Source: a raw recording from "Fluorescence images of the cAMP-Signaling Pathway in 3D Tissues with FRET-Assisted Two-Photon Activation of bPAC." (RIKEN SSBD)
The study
2pabPAC fuses the light-activated adenylyl cyclase bPAC to mTFP1, a two-photon antenna that passes energy to bPAC by FRET, so that cAMP production can be aimed at chosen cells in 3D tissue. PKA activity is read with the FRET sensor Booster-PKA in MDCK cysts and mouse liver.

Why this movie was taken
It is one of several control recordings of live MDCK (dog kidney) cysts carrying the sensor but no 2pabPAC, for comparison with cysts that have it. "2nd" in the file name may mean a repeat trial; cyst reuse is possible. Left: sensor brightness (grey). Right: smoothed acceptor/donor ratio over the baseline median, shaded by brightness, blue 0.80 through cyan, green and yellow to red 1.35 or more; higher means more PKA activity (channel identity inferred). Imaging at 1040 nm, mean of 5 planes 2 µm apart, 0.166 µm/pixel. Frames every 20 s: 5 baseline (0-80 s), 20 after local two-photon stimulation of 3 cells (153-533 s), 10 after whole-field one-photon light, probably blue (576-756 s). One black frame marks each pause, when light was presumably given; targets, doses and exact times are unknown. Motion and bleaching are uncorrected.

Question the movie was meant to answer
Without 2pabPAC, does the PKA sensor ratio change after either light stimulus, and if so where and when?

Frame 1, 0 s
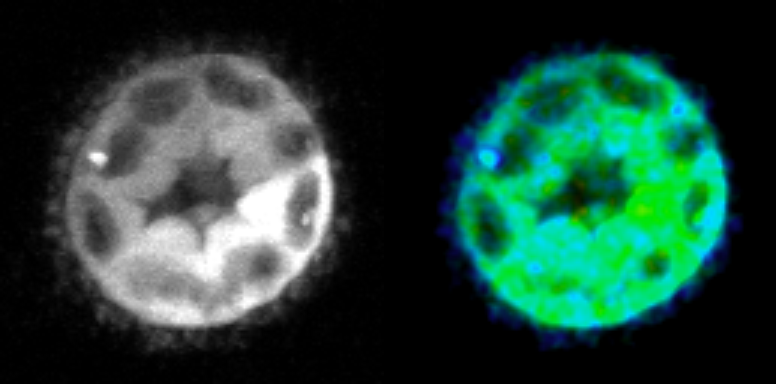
The MDCK cells have built a resting cyst, a single epithelial layer wrapped around a small closed lumen. Their domed apical faces bulge into the lumen, while their nuclei sit toward the basal, outer side. The nuclei appear as dark ovals because the sensor is mostly cytoplasmic, probably held out by a nuclear export signal ("NES" in the file name). Expression varies between cells, and one cell beside the lumen is far brighter than its neighbours, which reflects sensor amount, not PKA activity.

In such cells, adenylyl cyclases make cAMP, which frees PKA's catalytic subunits; phosphodiesterases and phosphatases reverse the signal. PKA phosphorylates Booster-PKA, whose phosphopeptide-binding domain then folds onto it and raises FRET. These cells lack 2pabPAC, so light has no introduced cyclase to drive. The test is whether local two-photon or whole-field light alone shifts the ratio, through photodamage, sensor photophysics or an endogenous response.

PKA activity now looks basal: most cytoplasm reads close to its baseline median. The brightest cell reads slightly higher, but one frame cannot separate a real difference from noise or detector saturation. The mottling is too fine to treat as signalling domains, and ratios in the dim lumen and nuclei are unreliable.

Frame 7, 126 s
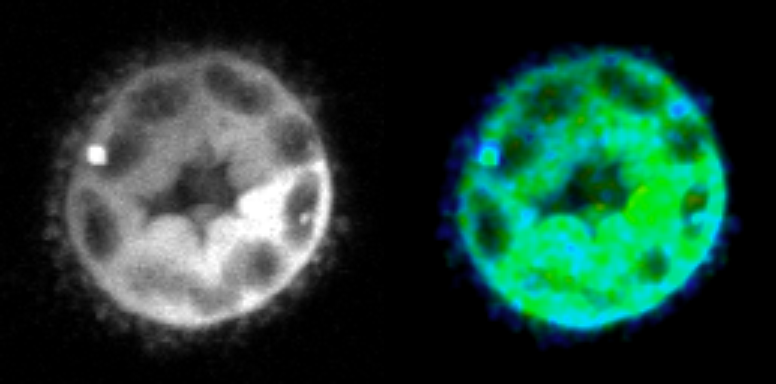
The MDCK cells keep PKA activity at its basal set point, both through the baseline and in this first frame after the local two-photon stimulus (about 153 s by the acquisition times). No cell or group of three cells rises above its earlier ratio, and the fine mottling reshuffles as much between baseline frames as across the stimulus. Basal cAMP production and breakdown, and PKA and phosphatase action on the sensor, are therefore probably still balanced.

The epithelium also stays intact: the apical domes, lumen outline and nuclei hold their shape without blebbing or swelling, arguing against gross photodamage. The quiet first frame is informative, because in companion cysts that carry 2pabPAC the stimulated cells already stand about 12% or more above baseline in the matching image. A slower response through the cells' own signalling remains possible.

The brightest cell reads about 5% high in every frame, so random noise is now an unlikely explanation. Because the offset precedes the stimulus, light did not cause it; detector saturation or a real cell-to-cell difference could.

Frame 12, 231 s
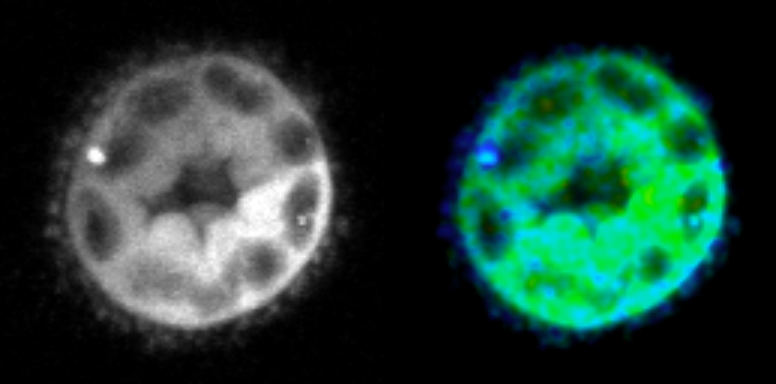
The MDCK cells still hold PKA activity near baseline about 100 s after the first post-stimulus image. No cell, cluster of three cells or spreading front departs steadily from its earlier ratio, and the patches that shift are no larger than the flicker between neighbouring frames. The slow response left open earlier is now less likely. In other cells, PKA reporters usually respond to a cAMP rise within tens of seconds to a few minutes, so the local light probably raised little or no cAMP here, although a weak or brief rise could be lost in the noise.

The brightest cell keeps its slight offset without a sustained climb. The compact bright body near the basal edge reads much lower in this last frame, but its ratio flickered throughout. It is probably aggregated or lysosomal sensor whose small movements between channel readings distort the ratio, so it says little about PKA.

The lumen and apical domes keep their shape, with still no sign of delayed photodamage.

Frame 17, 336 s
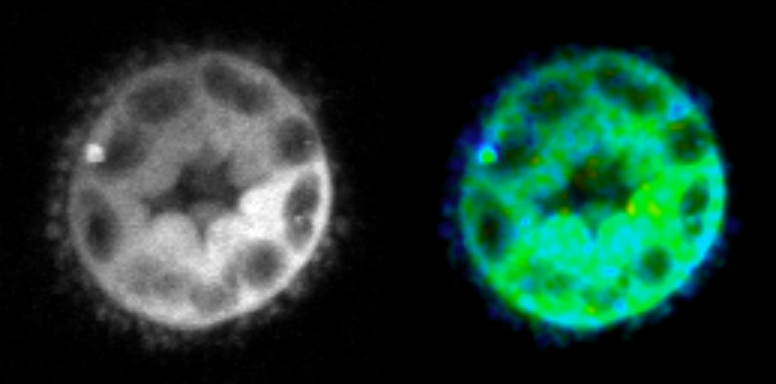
The MDCK cells still hold PKA activity at its resting balance about 200 s after the first post-stimulus image. No cell or group of three cells climbs or falls steadily, and no change passes from neighbour to neighbour. A cAMP rise large enough to shift the sensor clearly should probably have appeared by now, so the local light alone seems not to engage the cells' own cyclases strongly, though a small response remains possible.

The brightest cell keeps its pre-existing offset. A few higher spots dot its apical face in the latest frame, but spots of similar extent were already there at 84 s, before the stimulus, and at 210 s, so they are recurrent fluctuation rather than a PKA response. The compact basal body swings from well below baseline to about baseline while changing apparent shape, which supports a movement artefact rather than local signalling.

The domes and lumen remain intact, and the nuclei stay as dark relative to their cytoplasm as before, so the sensor remains largely excluded from them.

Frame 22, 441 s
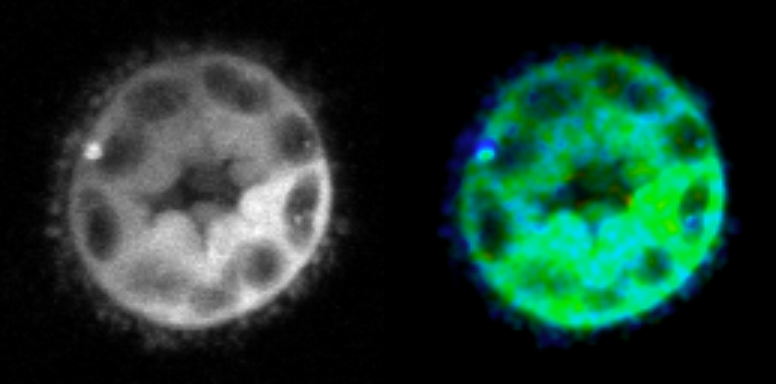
The MDCK cells still keep PKA activity at its resting balance about 300 s after the first post-stimulus image. No group of three cells departs steadily from its earlier ratio, and no rise spreads through the epithelium. With time now ample for sensor phosphorylation to accumulate, a strong delayed cAMP response to the local light looks increasingly unlikely, although a small or brief one could still be hidden by noise.

The brightest cell remains slightly high. The raised spots at its apical edge fade after 336 s and return by 420 s, and a few more now dot its cytoplasm, so this is fluctuation rather than a demonstrated PKA climb. The basal bright body now reads low on one side and near baseline on the other, further support for a movement artefact.

The apical domes across the lumen from the brightest cells show a clearer cleft between them, through slight apical movement or focal drift. The epithelium otherwise stays intact.

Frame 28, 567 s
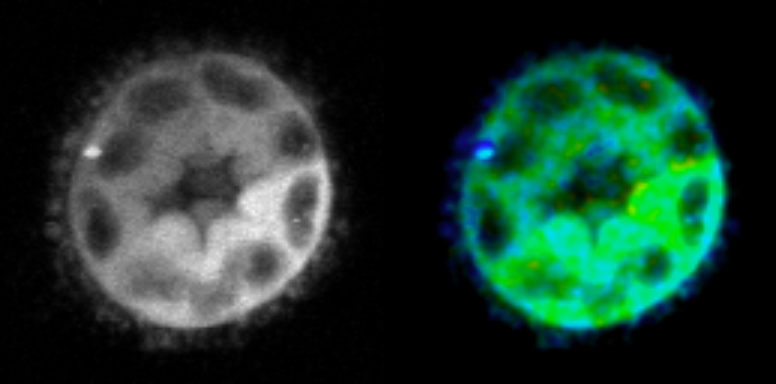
The MDCK cells finish the local-stimulus period with PKA activity still near its resting balance, and the first image after the whole-field light (about 576 s by the acquisition times) shows no immediate cyst-wide change. No three-cell group stands out by 525 s. The whole epithelium's ratio has crept up by about 1% since roughly 310 s, well after the local light and before the whole-field light; so slow and shared a creep as the sensor dims is probably uneven bleaching of donor and acceptor, though a small shared PKA rise cannot be excluded.

The whole-field light should reach every cell, yet the ratio takes no step beyond that creep. In companion cysts carrying 2pabPAC, the first image after this light is already about 16-23% higher across the cyst, so a comparable cAMP rise is absent here. A lasting light-induced change in the sensor should also appear at once, so its absence, with no sudden brightness loss, argues against strong photoconversion or bleaching. A weaker, slower endogenous response could still develop.

The brightest cell has higher spots at its apical edge and at one lateral border. Apical spots came and went before this light, and the border patch is new in one frame, so neither yet counts as a response. The domes and lumen remain intact.

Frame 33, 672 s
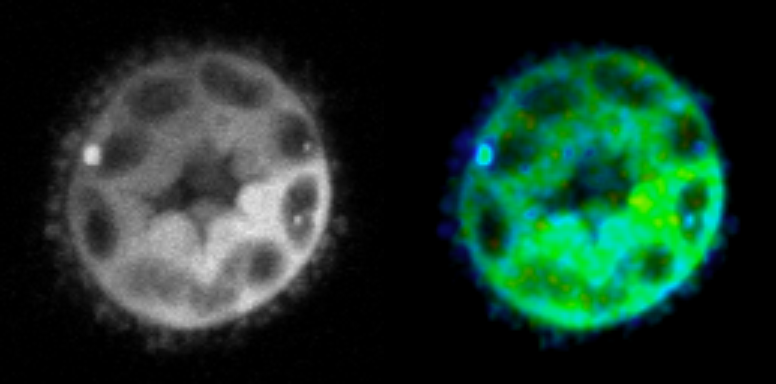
The MDCK cells keep PKA activity near its resting balance about 100 s after the first whole-field image, so broad light has probably not driven a strong cAMP rise through their own cyclases. The ratio does keep creeping up across the epithelium, at about 0.3% per minute, the same pace as before this light. The lower cell beside the lumen, opposite the upper nuclei, shares this climb: it dips slightly at 651 s but is about 3% above its early baseline by 672 s. Its rise is gradual and already under way before the light, which fits uneven bleaching better than a light-evoked response, although a weak PKA change could still be hidden.

The brightest cell's apical dome carries a slightly raised patch in most frames. It varies in place and strength and resembles spots seen before this light. The lateral-border patch from 567 s also fails to persist in place.

That apical dome looks rounder and more pinched from its neighbour by 672 s, through slight movement or focal drift. A small bright punctum beside the upper neighbour's nucleus grows clearer, possibly a vesicle or sensor aggregate moving into the imaged planes, while the one by the brightest cell's nucleus has been there since the start. The epithelium remains intact.

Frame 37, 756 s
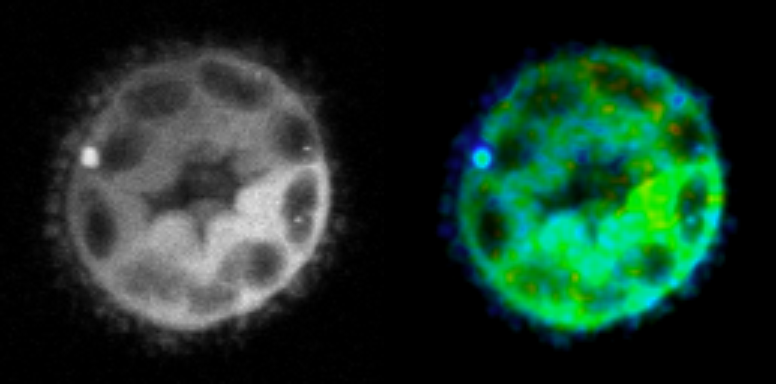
The MDCK cells end the recording with PKA activity still near its resting balance, about three minutes after the first whole-field image. Every cell should have received that light, yet no cell jumps. The epithelium as a whole ends about 1.5-2% above its early ratio, the end of a slow shared creep that began before this light and kept its pace through it. Without 2pabPAC, neither stimulus evokes a clear PKA response, so the light alone probably engages little of the cells' own cyclase activity. A weak response could still be hidden.

The brightest cell is the one caveat. Its raised patch is compact and apical at 672-693 s, then spreads through more of the cytoplasm by 756 s. Part of this is the shared creep, which the lower-left cell beside the lumen follows just as far, to about 3% above its start. The brightest cell adds only 1-2% beyond it, late and without a jump at the light, so uneven bleaching or a small cell-specific PKA change could explain it. New high specks around the upper nuclei appear in one frame, where sensor signal is dim.

That cell's apical dome loses its rounded, pinched outline, so the earlier rounding was reversible movement or focal drift, not progressive blebbing. The epithelium remains intact.

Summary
MDCK cells form a single epithelial layer around a small lumen, with domed apical faces and basally placed nuclei. Adenylyl cyclases make cAMP, which frees PKA's catalytic subunits; phosphodiesterases and phosphatases oppose the signal. Booster-PKA reports that balance because its phosphorylation raises FRET. These cells lack 2pabPAC, so light has no introduced cyclase to activate.

From 0 to 80 s, most cells sit at their resting PKA activity. From about 153 to 533 s, after the local two-photon stimulus, no group of three cells rises and no change spreads between neighbours. From roughly 310 s the ratio creeps up across the epithelium at about 0.3% per minute. From about 576 to 756 s, after whole-field light, that creep continues at the same pace without a step, ending about 1.5-2% above the start. The brightest cell reads about 5% high throughout, with scattered apical spots before either light and a broader raised patch by 756 s.

The cyst dims steadily by about 30%, mainly through bleaching. Its nuclei, lumen and domes remain recognisable throughout, without progressive blebbing or swelling, which argues against gross photodamage.

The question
Without 2pabPAC, neither stimulus produces a clear PKA response. After the local stimulus, 231 and 441 s resemble 0 s apart from shifting mottling. Across the whole-field light the cyst-wide ratio steps by no more than a few tenths of a percent. The slow shared rise starts before that light and is gradual, so it is probably unequal bleaching of donor and acceptor rather than PKA. In a second control recording of what appears to be this same cyst, the ratio drifts the other way, down about 11%, again without a clear step at either light, so slow drifts of this sensor are a poor guide to PKA.

The movie answers well for strong responses and partly for weak ones. In two companion cysts with 2pabPAC, stimulated cells are already 12-16% up in the first image after local light, and the cyst 16-23% up after whole-field light; such changes would have been obvious here. A change below about 1% cyst-wide, or a few percent in one cell, could be hidden, as could a rise that ended during a pause. Targets and doses are unknown, and this cyst itself was not shown to respond.

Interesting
1. The brightest cell's offset is already there at 0 s and changes little while the cyst loses about a quarter of its brightness, which argues against detector clipping as its main cause. Clipped acceptor signal would also lower the ratio, not raise it. Higher basal PKA activity or a sensor-level difference could explain it. Late in the movie the cell gains 1-2% beyond the shared creep; faster donor bleaching or a small real rise could do this. A phosphorylation-dead sensor and a PKA inhibitor would separate these.

2. A compact bright body near the basal edge persists, shifts outward by about 1 µm and often reads low. It is probably aggregated or lysosomal sensor, with movement between channel readings distorting its ratio; low pH might contribute. Confidence is moderate. A lysosome dye and simultaneous channel detection would test this.

3. The lumen stays small and star-shaped between bulging apical domes. In other MDCK spheroids, inward-bowed apical faces are common, and lumen shape follows cell packing and apico-basal polarity without needing luminal pressure (PMC8460836), so this lumen is probably under little pressure. In MDCK cysts, cAMP also drives CFTR-dependent chloride and fluid secretion that enlarges the cyst (PMC3594167), so low resting cAMP might contribute. That part is speculative. Forskolin, with and without a CFTR inhibitor, could test it while also checking the sensor in this cyst.

